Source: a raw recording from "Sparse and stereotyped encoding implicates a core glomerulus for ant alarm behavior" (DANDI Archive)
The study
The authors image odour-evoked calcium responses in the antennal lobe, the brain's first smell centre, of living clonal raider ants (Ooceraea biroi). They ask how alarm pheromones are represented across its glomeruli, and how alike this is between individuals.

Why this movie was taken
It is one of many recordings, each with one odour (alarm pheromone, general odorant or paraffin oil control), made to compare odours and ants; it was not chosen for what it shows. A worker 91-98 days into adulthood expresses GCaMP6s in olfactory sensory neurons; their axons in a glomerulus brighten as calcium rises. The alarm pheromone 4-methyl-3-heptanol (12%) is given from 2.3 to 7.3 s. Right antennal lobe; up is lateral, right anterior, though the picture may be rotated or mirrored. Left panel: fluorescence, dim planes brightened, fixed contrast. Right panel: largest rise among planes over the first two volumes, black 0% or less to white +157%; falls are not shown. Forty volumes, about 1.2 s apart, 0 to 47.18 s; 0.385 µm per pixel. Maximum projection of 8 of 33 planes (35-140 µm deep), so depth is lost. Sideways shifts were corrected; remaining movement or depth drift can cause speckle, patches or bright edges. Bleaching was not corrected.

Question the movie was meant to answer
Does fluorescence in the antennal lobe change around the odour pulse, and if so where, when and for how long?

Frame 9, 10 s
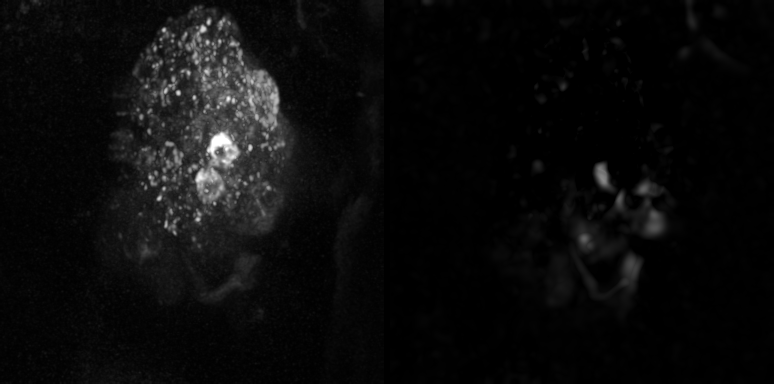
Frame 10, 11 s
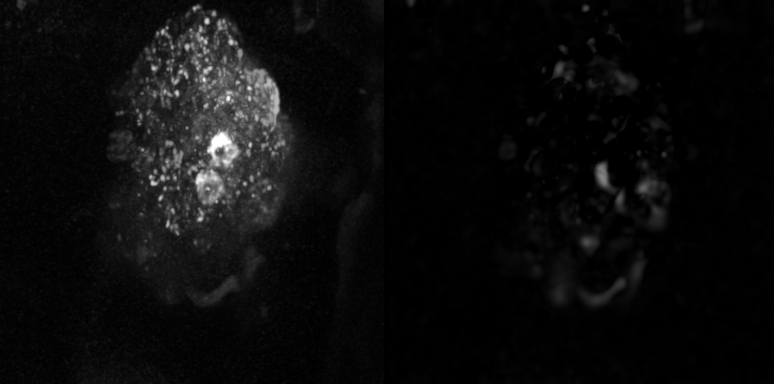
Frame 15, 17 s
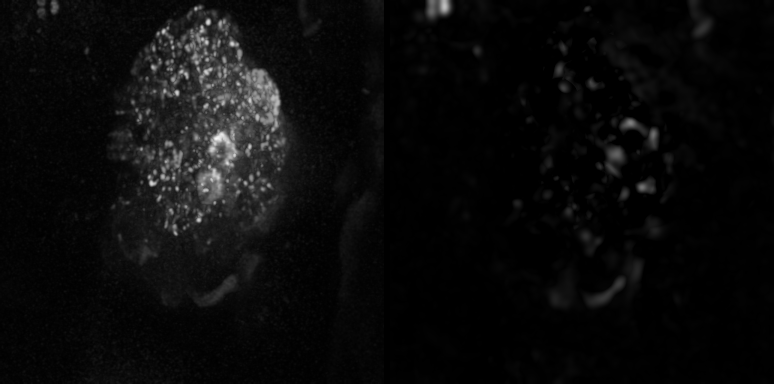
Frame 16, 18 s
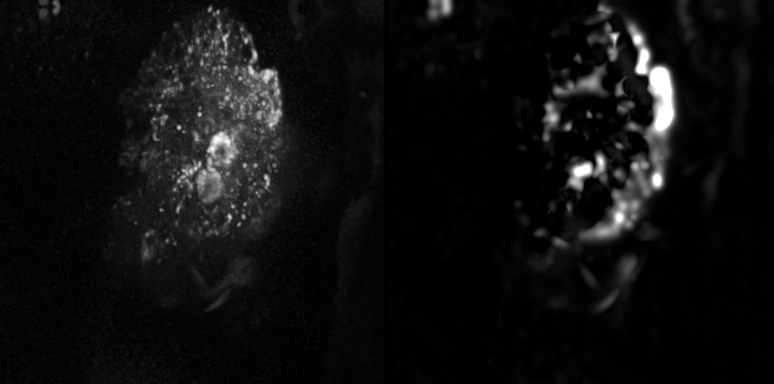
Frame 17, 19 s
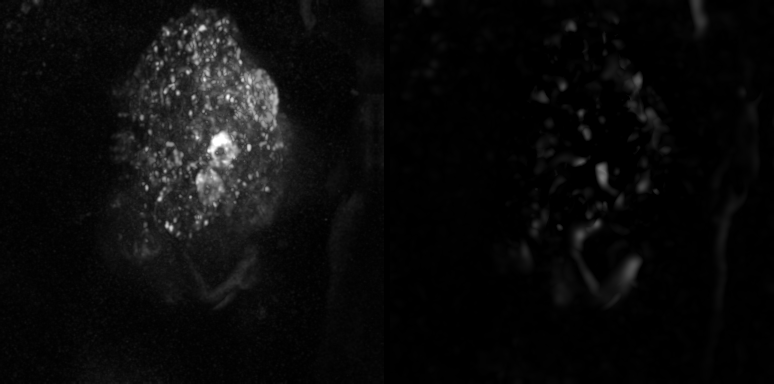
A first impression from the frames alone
Late, sustained rise in one small crescent, outlasting the alarm pheromone by 15 s or more. Seen: the crescent is absent at 7-8 s, near full strength in one volume at 10 s, still strong in place at 21 s, and almost gone by 38 s. It survives several strand shapes and returns after the 18 s and 23 s displacements. Volumes with closely matching puncta separate time from position: absent at 7 s and strong at 12 s, strong at 16 s and a trace at 39 s. Inference: calcium held up in a fixed set of sensory axons fits best. Its long plateau suggests lingering odorant, slow calcium removal or persistent firing. The abrupt start in a volume that also shifted keeps movement possible.

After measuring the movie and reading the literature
Slow alarm-scent response in one small brain spot
In one ant, after a 5-second puff of alarm pheromone, a small spot in the first smell centre brightens at about 10 s and stays raised, with gaps when the tissue moves, until about 28 s; a second trial gives a weaker rise at the same place, so an ordinary slow odour response is more likely than movement alone, which is not ruled out.

No oil trial, red marker or full depth stack was available, so a depth movement linked to the odour remains possible. With that limit, the crescent noted by the first reader is real in the pixels. Its displayed rise is 6-18% from 2.4 to 8.5 s, 69% at 9.7 s, 73% at 20.6 s, 47% at 27.8 s and 14% or less from 37.5 s. It is not a continuous plateau: it drops to 6-24% in frames 15, 20, 22 and 23, when the brightest glomerulus also dims.

The projection could have produced it. The right panel takes the largest change among eight planes separated by 15 um, so a few micrometres of depth movement can make a bright edge; the raw left panel shows no step at the crescent itself, only at its upper end. The onset volume shifts locally by 1.3 px, and the signal afterwards follows the brightest glomerulus (r 0.79).

Comparing each early frame with later frames in which the rest of the lobe looks most alike addresses this. The site is lower before than after in 6 of 6 frames (median 42%). In a second trial of the same odour in the same ant it is again 6 of 6, but weaker (21%). With isopropanol it is 3 of 6 (1%). The local step maps of the two same-odour trials agree at 0.70 with hand-grouped positions and 0.61 with automatic matching, where 0.4% of displaced placements do as well or better. Peaks of the same size as the repeat's step occur elsewhere in its control interval, and its later decline is not specific to the site. Location and repetition, not size, carry the case.

The best reading, about 75%, is an odour-evoked calcium rise in sensory axons of a small or partly sectioned glomerulus. That cause is inferred. The timing is ordinary: the group's later Methods use frames 1-5 as baseline and 9-14 as the peak, and in two of three other ants other sites step most at the same time. 'Late' is relative to the valve; arrival at the antenna was not measured. Lingering odour, slow indicator, slow calcium removal and persistent firing cannot be told apart.

The source paper could not be opened. The nearest paper read, PMC11265976, reports sparse responses of this kind in named glomeruli; whether this is one of them is unknown. Fly sensory axons also show prolonged responses. What is left as new is one site in one ant.

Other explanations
1. Depth drift moving an edge of a bright glomerulus through a plane, about 20%, including movement triggered by the odour. For: the shift at onset, loss in displaced frames, covariation with the brightest glomerulus, an uncovered projection, and crescent-shaped edges at other times in the isopropanol movie. Against: matched-frame tests in 6 of 6 frames in both same-odour trials but not with isopropanol, no prediction from position (r -0.04), and little change in texture of the two glomeruli (0.94 across the onset, 0.95-0.96 within blocks). Matching used the rest of the lobe, so a purely local depth change is tested only by that texture measure.
2. Spontaneous activity unrelated to odour, about 5%. Against: same site and similar timing in 2 of 2 trials. Two trials cannot exclude coincidence.
3. Within the calcium reading: lingering odour, slow delivery, slow calcium removal or indicator, or persistent firing. Nothing here separates them.

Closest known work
PMC11265976 (opened), the nearest: same group, transgenic line and rig. Same: sparse responses to 4-methyl-3-heptanol in few glomeruli; baseline frames 1-5 'before calcium responses were typically detected', peak frames 9-14, area summed over frames 6-40; some trials excluded for motion artefacts. It also notes a slower decline for 3-hexanone in PGb in older ants. Differs: ages and concentrations, whole glomeruli in single planes. Left as new: only this particular site and its time course in one ant.
PMC5960692 (opened at passages): prolonged calcium responses outlasting a 10 s odour occur in fruit-fly sensory axons. Differs: species and odours.
PMC11449909 (search result only, not opened): moth pheromone neurons and stimulus duration.

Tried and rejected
Saturation: none in the mask. Sideways shift as sole cause: local shift near 0 at frames 12-14 while the rise is 53-71%. Position as sole cause: matched frames say no. Direct reading of the repeat: misleading, since its baseline frames match neither position well, so it was compared within positions and by automatic matching. My first claim that all three other ants share the time course was narrowed: sites had been picked by a rise-and-decay template, and with onset varied, rec_15999591 and rec_15993255 have their largest step at the odour onset but rec_15995499 has larger ones later (268% against 41%). Naming the site PGa or PGb: not possible here.

